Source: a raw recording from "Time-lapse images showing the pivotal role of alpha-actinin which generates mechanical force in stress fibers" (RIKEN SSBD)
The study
The authors work with mouse C2C12 myoblasts expressing either an shRNA against all four isoforms of the actin crosslinker alpha-actinin (a knockdown, not a knockout) or a non-targeting shRNA. The dataset holds confocal time-lapse of myosin IIA and actin in stress fibers, FRAP of GFP-actin, and 4-hour migration movies on glass or 2.3 kPa polyacrylamide gel.

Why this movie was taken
It is one of several single-cell migration recordings, made for knockdown and control cells. Here knockdown cells were seeded sparsely on fibronectin-coated glass and grown overnight. It is a single phase-contrast panel (grey, no fluorescence; Nikon BioStation IM, 37 °C, 5% CO2), so actin and alpha-actinin are not labelled. There are 25 frames, 10 min apart, from 0 to 240 min; 0.441 µm per pixel, field 353 × 265 µm. No stimulus or drug is recorded. Seven focal planes 2 µm apart were taken; only the sharpest overall is shown, throughout. Contrast is fixed, so bright halos can clip, and drift and background are uncorrected. Stationary blurred rings are probably out-of-focus material or optics, and a brightness change across the whole field is probably instrumental (both inferred).

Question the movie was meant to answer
How do sparse myoblasts with reduced alpha-actinin move and change shape on glass over four hours?

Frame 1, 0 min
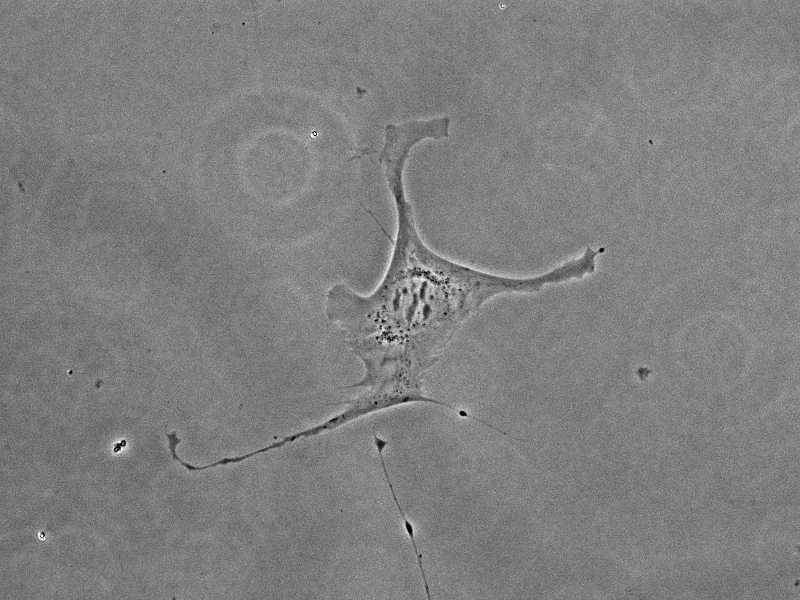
A single C2C12 myoblast is crawling, or trying to, on stiff, fibronectin-coated glass. Normally such a cell pushes its front out by actin polymerisation and grips fibronectin through integrin adhesions. Myosin II pulling on stress fibers then hauls the body forward and peels off the rear. Alpha-actinin crosslinks actin in stress fibers and helps tie it to adhesions, so the movie asks how shape and movement play out when this crosslinker is reduced. None of these proteins is labelled; phase contrast shows only thickness and density.

The cell is well spread but multipolar, with no single clear front. One arm ends in a flat, widened tip, another carries a small ragged tip, and a thin rounded lamella extends from the side of the body. Opposite the first arm, a process roughly 110 µm long tapers to a small foot, probably a poorly retracted tail. The smooth concave edges between arms suggest that the cortex is still under tension between adhesion sites. The nucleus holds several dark, elongated nucleoli and is flanked by dense granules, probably lysosomes or lipid droplets. A separate beaded strand below could be another cell's process or a remnant left behind. One frame cannot show which arms are advancing.

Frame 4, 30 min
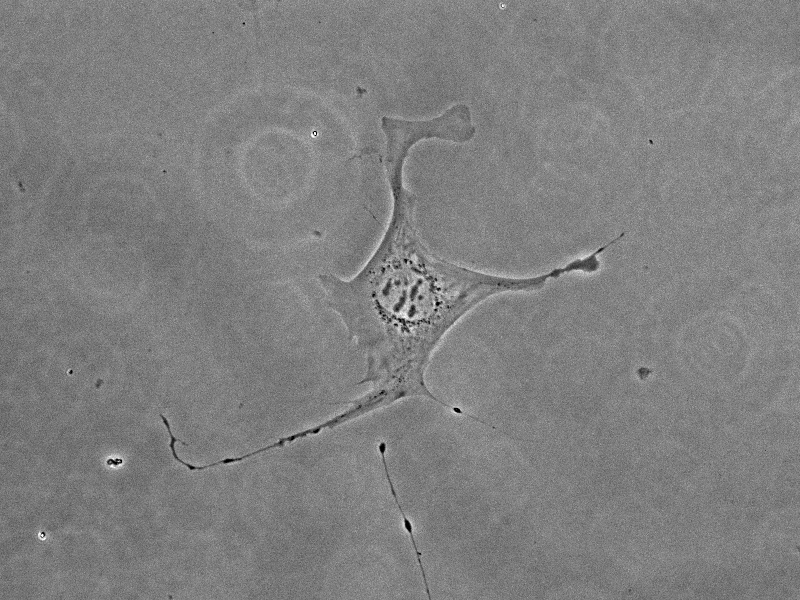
The cell is remodelling its edge on several sides without moving its body: the nucleus stays within a few micrometres of its starting place. The upper arm is the only one that gains ground steadily, its flat tip spreading about 10–15 µm sideways, probably by sustained actin polymerisation with new adhesions behind it.

The side arm is less stable. It spread a small paddle by 10 min, which had collapsed to a beaded thread by 20 min, and a swelling now sits part-way along that thread. The rounded lamella has shrunk to a pointed, concave edge, and the opposite flank has drawn into a smooth arc, as expected when contraction outlasts adhesion between anchored points. Reduced alpha-actinin might weaken such adhesions, but without a control this is a guess.

The tail's foot creeps about 9 µm further from the body, first ruffling and then thinning to a strand, so even the tail end can still protrude. The tail has not shortened, so it probably still anchors the cell. Granules that lay in two clusters now ring the nucleus, through transport or narrowing of the body.

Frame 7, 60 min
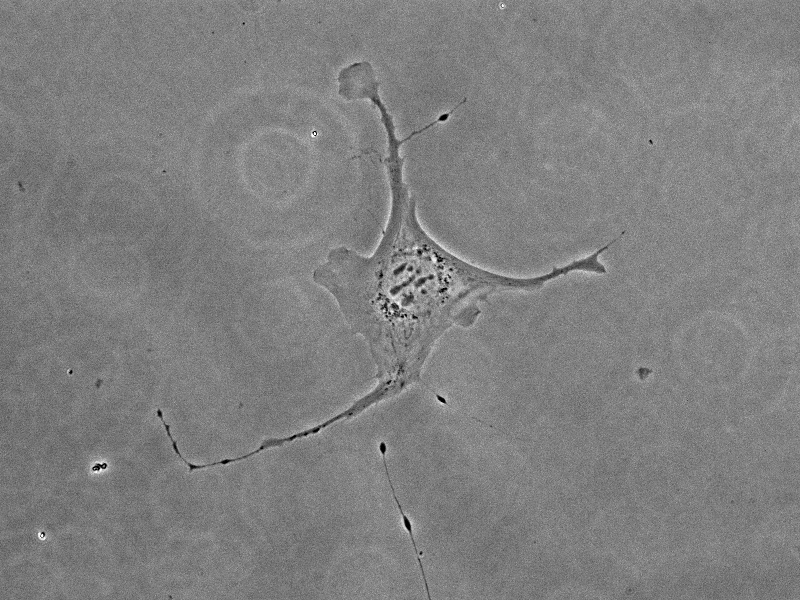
The cell switches direction within its leading arm, while the body barely follows. The sideways lobe of the upper arm, which I had called steadily advancing, proved temporary. At 40 min a second, ruffled lobe grew from the arm's other corner. By 50 min the older lobe had collapsed to a thread with a dense bead, and the new one had moved about 25–30 µm outward by 60 min, leaving a narrow stalk. This looks like competition between two fronts, probably for actin, Rac activity or membrane; failed adhesion under the older lobe is another explanation.

New protrusion continues elsewhere: the flank lamella has re-expanded, and a small paddle breaks the formerly smooth arc below the side arm. The nucleus shifts only about 5 µm, but its nucleoli have turned together by roughly 25–30°, so the nucleus has probably rotated under uneven cytoskeletal forces. The long tail still holds. Protrusion is therefore active, but not yet matched by body translocation or rear release; whether the knockdown causes this needs the control.

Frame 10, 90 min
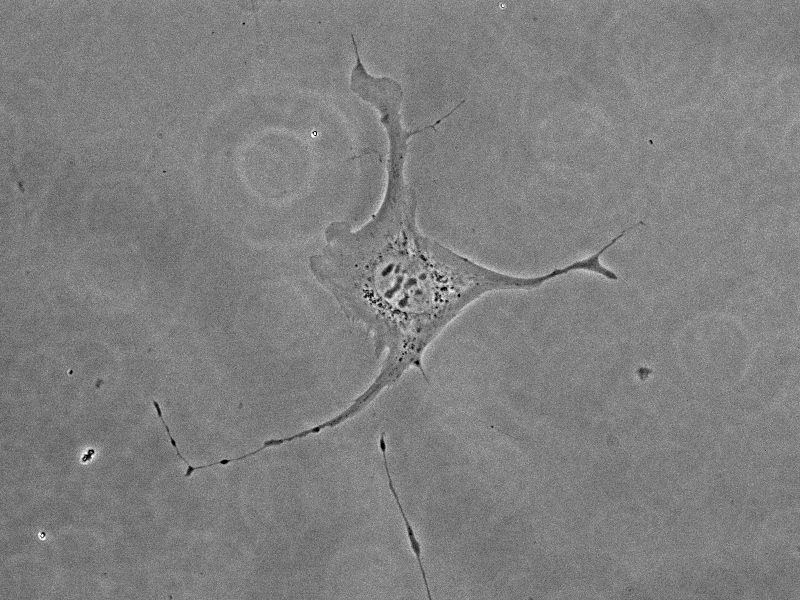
The cell again abandons a leading lobe and reuses the same arm, so its polarity remains short-lived. By 70 min the lobe I saw winning at 60 min had thinned to a beaded thread while the arm broadened behind it. The arm then briefly spread toward the older side thread, and by 90 min it had rebuilt a flat, two-lobed tip. The flank lamella follows a similar cycle, swelling into a broad lobe at 70 min and fraying by 90 min.

Retracted material seems to be recovered. The bead on the side thread dwindles as the arm spreads toward it, and another, below the body, travels about 20 µm inward to the cell edge. Cortical tension or actomyosin pulling could draw cytoplasm back along these threads.

Meanwhile the paddle below the side arm disappears and that flank tightens into a concave arc, while the side arm's thin prong lengthens by roughly 10 µm. The nucleus moves only about 4 µm, and its nucleoli swing back by roughly 10–20°, against the earlier turn, so the torque on the nucleus is not steady. The tail still holds, so opposing anchors probably keep protrusion from becoming travel.

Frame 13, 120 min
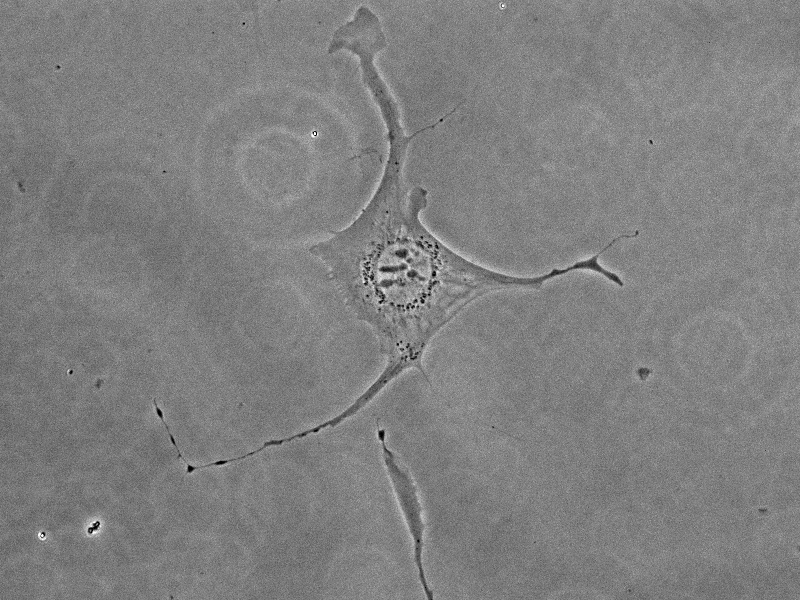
The cell has settled, for now, on one front: the upper arm. Its tip regrows along the thin spike ahead of it and, by 120 min, has become a fan about 25 µm further out, probably by actin polymerisation along a path that is still attached. The arm's spread toward the older side thread at 100 min is gone by 110 min, while the flank lamella frays and shrinks to a point. A new small lobe appears where the upper and side arms meet.

The body follows weakly. The nucleus shifts about 6 µm toward the upper arm, its nucleoli swing forward again by about 45°, reversing the small backward turn, and granules encircle it. Fine lines run into the side arm, possibly actin bundles surviving the knockdown. The tail's bend stays fixed, so it still resists.

The separate strand now looks less like an inert remnant: a flat swelling enters from below at 110 min and spreads about 40 µm along it by 120 min, so it is probably a neighbouring cell's living process.

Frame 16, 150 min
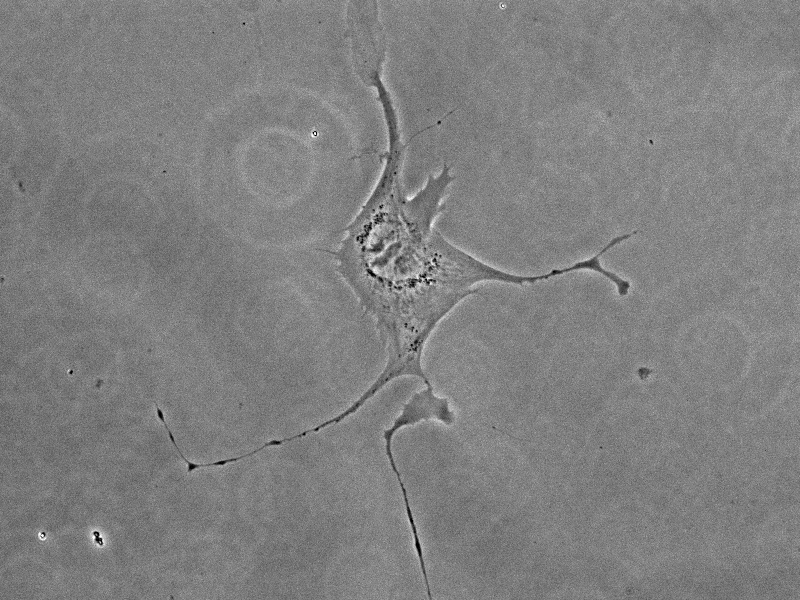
The cell now couples protrusion to body movement more clearly than before. The upper arm's front advances out of view, leaving a narrow neck, and by 150 min a thin lamella about 15 µm wide occupies the arm at the field edge. The nucleus follows by roughly 10 µm. Meanwhile the flank lamella retracts to thin spikes, probably retraction fibres held by remaining adhesions.

Yet polarity is still shared. The small lobe between the upper and side arms grows to about 30 µm as a rounded fan, then becomes ragged with concave edges, suggesting contraction between anchored points. The nucleoli turn about 70° in one sense by 140 min, perhaps through unbalanced actomyosin or dynein forces. They then lose contrast, by roughly 30% over the half hour, while the granules around them stay crisp, so the last step of the turn cannot be read. The nucleus may be thickening, or preparing for division. The tail's bend still holds.

The neighbour's swelling reaches its process tip and opens into a fan, confirming living protrusion and probably delivering cytoplasm and actin. By 150 min the fan appears to meet a spike at our cell's tail base, but phase contrast cannot show adhesion.

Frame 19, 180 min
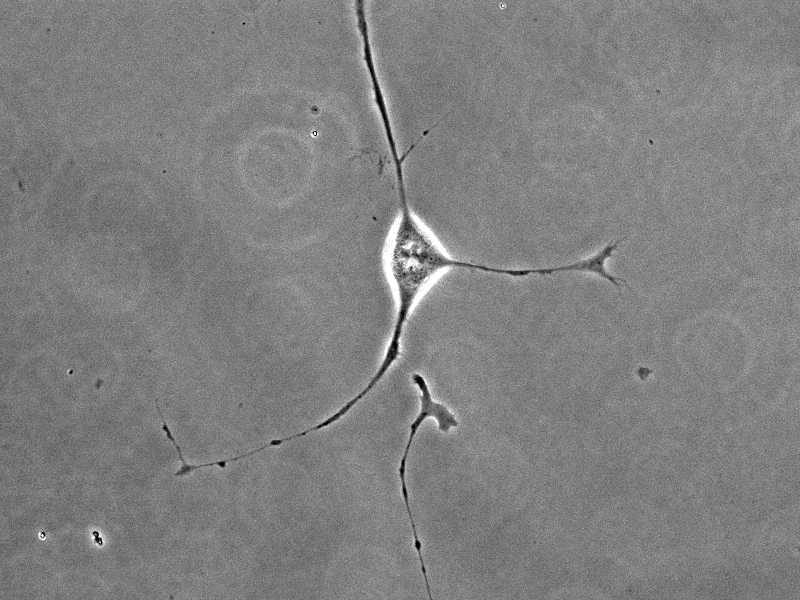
The cell has entered mitosis, and its migration has given way to rounding. The nucleoli, already paler at 150 min, fade further by 160 and are no longer distinguishable at 170, when the rounder nucleus looks granular inside its ring of granules. This fits prophase, with condensing chromatin and dissolving nucleoli. By 180 min the nuclear outline is gone and a dark bar about 2 µm thick crosses the body between two clear zones. It is probably a metaphase plate with spindle on either side. It lies roughly across the line joining upper arm and tail, and it makes stress-driven collapse unlikely.

The body edges and small lobe shrink through 170 min, but the arm ends still protrude: the upper arm's outer lamella, a mere thread at 160, reopens, and the side arm's fork fills into a fan. Then, within ten minutes, the body contracts to about 25 µm wide and thickens enough to produce a strong halo. In other cells, CDK1–cyclin B1 triggers kindlin loss and adhesion disassembly (PMC9106588), while Ect2 and RhoA stiffen the cortex (PMC3763371).

Rounding is incomplete because the arms and tail stay anchored, and the side arm pulls straight as its fan retracts to fibres. The coupling at 150 min was not sustained, and the neighbour's fan shrinks and separates.

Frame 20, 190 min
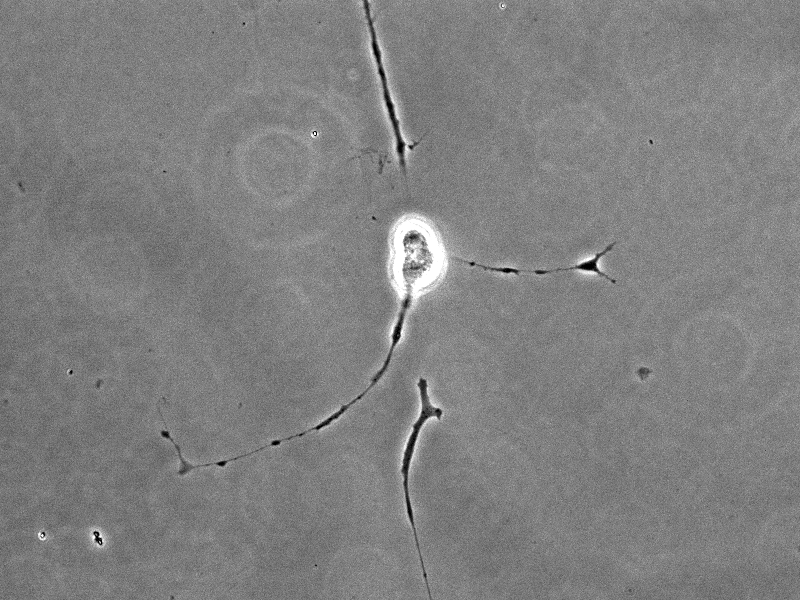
The cell has probably entered anaphase as its body completes most of its rounding. Two dark patches now sit about 14 µm apart at opposite ends of the body, on the line joining upper arm and tail, where a single bar lay ten minutes ago; they are probably the separating chromosome sets. The triangular body has become a compact oval, about 26 by 39 µm including its strong halo, as expected when cortical myosin tension and internal pressure overcome weakened adhesions. No blebs appear.

The arms are left behind as thin tethers, and their cytoplasm gathers into beads. The side arm is now thread-like beside the body, and its fan has shrunk to a dense knot on two fibres. Such pearling is expected where membrane tension acts on a tube with little actin support. The upper arm fades out roughly 20 µm short of the body, and its side branch point shifts about 7 µm outward, so this link may have thinned or snapped; the raised body could also put it out of focus. A tail swelling moves about 9 µm bodyward, while the tail's bend stays anchored.

The neighbour's fan contracts as its process thickens behind it, probably recovering cytoplasm.

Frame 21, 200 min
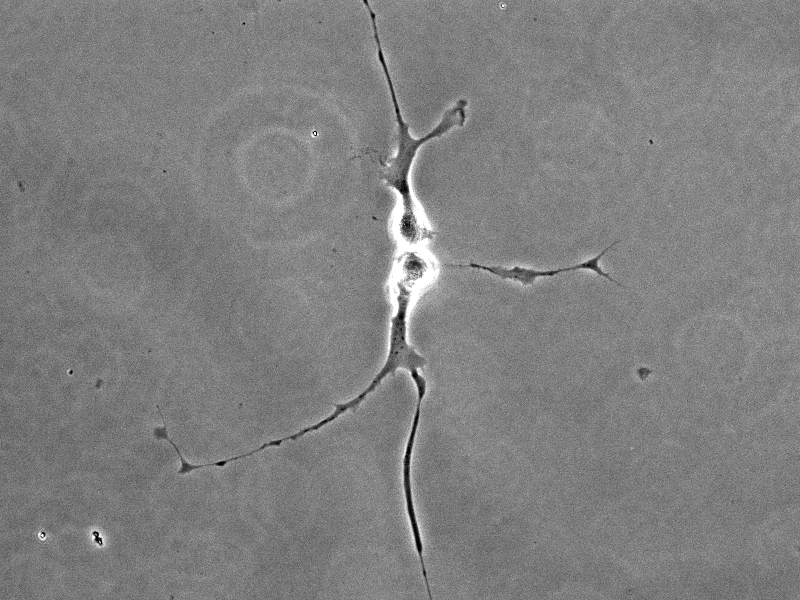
The cell has divided, which completes its mitosis and rules out stress-driven collapse. Between frames the single oval becomes two bodies about 20 µm apart, each with a dense centre that is probably a re-forming nucleus. The furrow ingressed despite the knockdown treatment, but the halo hides any midbody, so abscission cannot be judged.

The daughters separate along the line joining upper arm and tail, the same axis as the two dark patches at 190 min. In other cells, retraction fibres help position the spindle and guide daughters back over the mother's footprint (PMC7614879). Each daughter already respreads along its inherited process, probably as falling Cdk1 activity restores adhesion. The upper arm refills and sends out a branch about 30 µm long, following the path of the old side thread, so it probably had not snapped. Granular cytoplasm widens the tail base, where a new lamella appears to meet the neighbour's tip. Even the side arm's bead flattens into a ragged lamella, probably still connected to the lower daughter by its thin thread.

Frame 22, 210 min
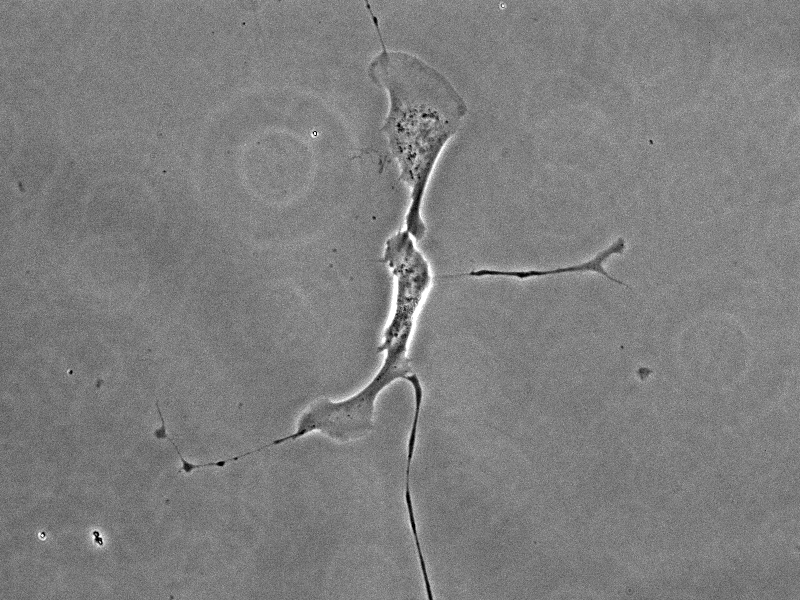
The daughters reverse mitotic rounding and crawl apart, pulling on the two processes they inherited. Both lose the strong halo and flatten enough for granules to reappear, as expected if integrin adhesions re-form as Cdk1 activity falls. The upper daughter's granular centre moves roughly 35–40 µm in ten minutes, far faster than the mother ever travelled. Its smooth lamella, about 40 µm wide, fills the angle between the upper arm and its branch, probably by branched actin growth over already adhesive paths. The lower daughter's contents shift only about 15 µm, but it sends a fan some 50 µm along the tail.

Each daughter thus has one dominant front pointing away from its sister, so whatever alpha-actinin remains is enough for brisk polarised spreading. Daughters of a non-targeting control cell in the same dataset also fan out rapidly away from each other. The upper daughter's tapered rear still meets the lower one; abscission remains unresolved.

The side arm's middle lamella collapses back to a dense cord while its outer fork flattens into a lobe, so its cytoplasm is probably shifting along it. The neighbour's tip now forms a smooth arch with the tail base, suggesting tension across a contact.

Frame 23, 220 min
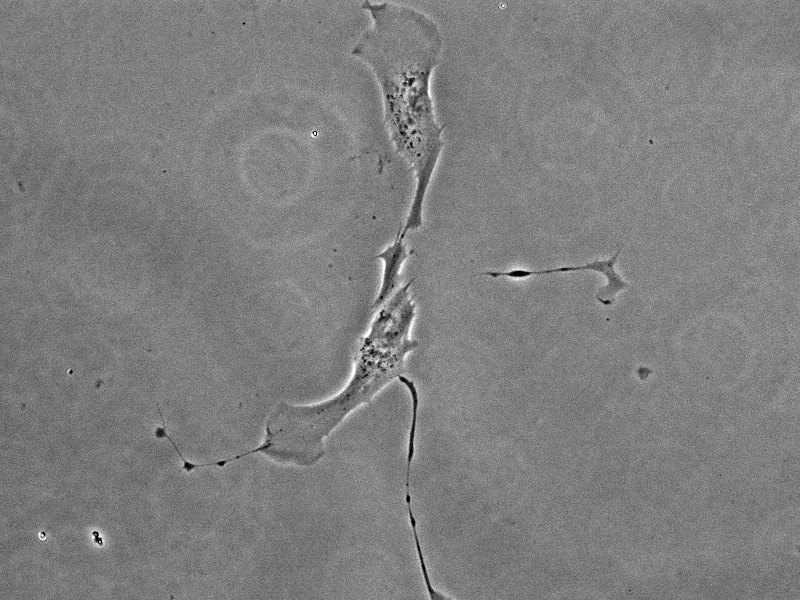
The daughters keep crawling apart, and the link between them is thinning. The upper daughter's lamella advances about 20 µm and its granules follow by about 15 µm, leaving a drawn-out rear. The lower daughter now moves faster: its contents shift roughly 20 µm towards the tail while its fan gains about 15–20 µm. Serrated edges and spikes behind it suggest contraction against lingering adhesions. Only fine strands leave the upper daughter's rear, one carrying a dense dot that could be a midbody. They meet a spindle-shaped segment that a bright boundary partly separates from the lower daughter. That segment could belong to either cell, so abscission remains unproven.

A paler area with dark patches in the lower daughter is probably its re-forming nucleus.

The side arm's connecting thread is no longer visible, so it has probably severed. Its cytoplasm gathers into a thick bead, yet its tip spreads a curved lamella, suggesting local actin still works without the cell body.

The neighbour's arch sharpens to a corner and its process beads, perhaps as tension redistributes across the contact.

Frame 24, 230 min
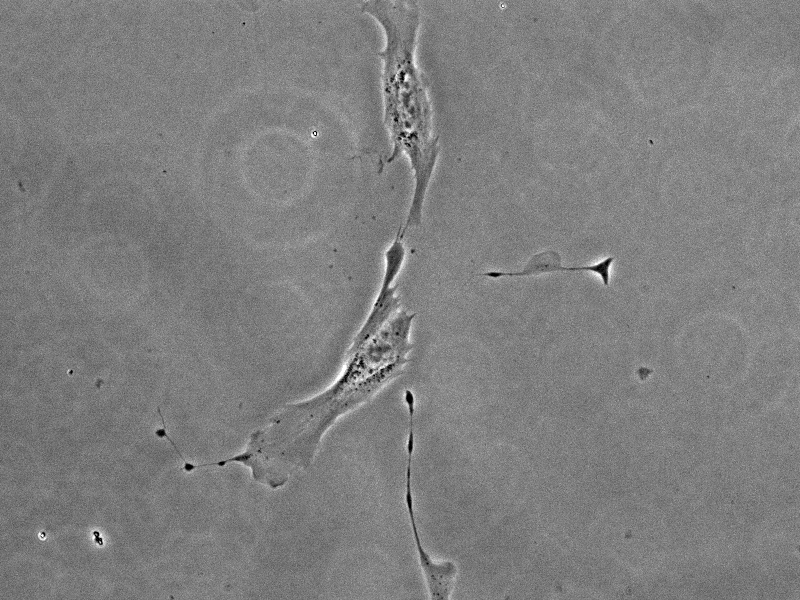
The lower daughter loses its neighbour contact while continuing its separation from its sister. The neighbour's tip pulls back about 8 µm into a rounded bulb and its process straightens, so the sharp corner at 220 min was probably a contact under tension that gave way. A flat lobe then enters along that process from below, another travelling swelling.

The lower daughter's nucleus is clearer, with dark patches that are probably re-forming nucleoli, and shifts about 12 µm towards the tail as its fan advances roughly 10 µm. The spindle-shaped segment of uncertain ownership now runs smoothly into this daughter, so it is probably its trailing rear, rounding as its spikes withdraw. Fine strands still reach the sister, leaving abscission unproven. The upper daughter's front leaves view, while its body narrows and its granules and rear stay put.

The side arm, probably severed, swaps fronts: its tip contracts to a dense knot while a thin lamella about 16–18 µm wide spreads from its middle. Local actin and myosin probably still work there without a nucleus, though neither is labelled.

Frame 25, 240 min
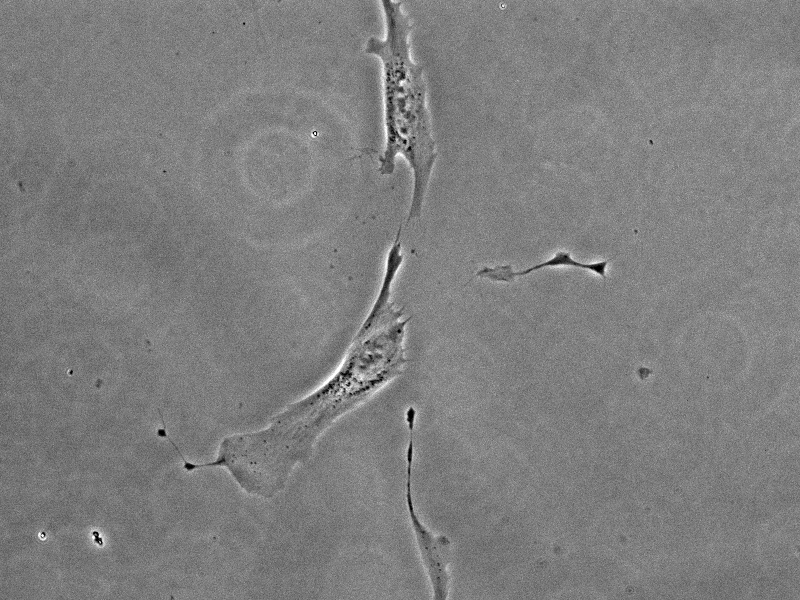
The daughters end the recording polarised apart but travelling more slowly. The lower daughter's nucleus moves only about 5 µm, while its fan advances roughly 10 µm along the tail and takes in the nearest bead, probably by spreading over this adhesive path. Its rear narrows, and one very faint strand still points to the sister, so abscission remains unproven. The upper daughter's granules barely move. Its leading neck narrows, while small lobes open on its flank and rear, the rear one probably recovering a fragment left on the glass earlier.

The side arm, probably severed, switches fronts again: its middle lamella contracts to a dense knot as its inner bead flattens to about 15–17 µm. Protrusion and contraction therefore alternate without a nucleus, but the fragment barely travels. The neighbour's tip retracts another 7–8 µm while its granule-bearing swelling advances.

Over four hours, this knockdown cell protruded actively but travelled little before mitosis, then divided into daughters that moved faster. A non-targeting control cell in the dataset also divides into fast-separating daughters, so that burst alone cannot be attributed to alpha-actinin loss.

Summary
A crawling myoblast must couple actin-driven protrusion and integrin grip to contraction and rear release. From 0 to 150 min this knockdown cell protruded repeatedly, but its fronts competed and collapsed while its long tail stayed anchored. Its nucleus turned one way, back, and on again, yet moved only about 20 µm, half of it after 120 min as the body followed the upper arm.

The cell then entered mitosis. Its nucleoli paled from about 130 min and were gone at 170. At 180 min the body had contracted around a probable metaphase plate. At 190 min it was a compact oval with two dark patches 14 µm apart, probably anaphase chromosomes. Cortical tension and weakened adhesion probably drove the rounding. Its arms persisted as thin tethers. Two daughters had appeared by 200 min, confirming division.

By 210 min the daughters were respreading in opposite directions along the mother's upper arm and tail, probably over adhesions left in place. They slowed by 240 min, with a faint strand still between them, so abscission is unproven. The side arm was left behind, probably severed by 220 min, yet kept changing shape. A neighbour's process touched the lower daughter, apparently under tension, and withdrew by 230 min.

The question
The movie answers this partly. It clearly shows how this one cell behaved: before division it was multipolar, with short-lived fronts, a persistent tail and little net travel (0–150 min; compare 0 and 90 min). Mitotic rounding then replaced migration (180–190 min). Afterwards each daughter was elongated with one dominant front, and they moved faster apart (210–240 min). That burst is post-mitotic respreading, so it should not be pooled with ordinary migration speed.

This movie alone cannot show whether reduced alpha-actinin caused any of this: it has no knockdown level or actin label, follows one founding cell, and partly loses the upper daughter. Two control movies caution against it. In one, undivided cells shifted roughly 10–55 µm in four hours, overlapping the 10–20 µm of two other knockdown cells, and one was also multipolar. In the other, a cell kept processes through mitosis, divided into fast-separating daughters and left beads behind. Fibroblasts lacking alpha-actinin-4 do make several tail-like structures without a dominant protrusion (PMC2978680), so the shape is compatible with a knockdown effect, but many more cells are needed.

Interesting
1. The nucleus turned repeatedly while the cell stayed nearly in place (30–140 min), reversing briefly between 60 and 90 min. Changing actomyosin or dynein forces, or looser nuclear anchorage, could explain this. Rotation is clear to 140 min; later the nucleoli are too pale to follow. Labelled chromatin imaged every minute in knockdown, control and rescued cells, with dynein or myosin inhibited, would test it.

2. The stranded side arm alternated protrusion and contraction without a nucleus but barely travelled (220–240 min). Local actin and myosin may suffice for shape change but not lasting polarity. The shape changes are clear; severing is likely. A membrane dye with laser cutting would test isolation, and labelled actin and myosin would show the machinery.

3. The probable metaphase plate lay across the upper arm–tail line, and both daughters spread along those processes (180–240 min). In other cells retraction fibres help position the spindle and guide respreading (PMC7614879). The alignment is clear, its cause unproven. Cutting one process before anaphase, with labelled spindle and integrins, would test both.

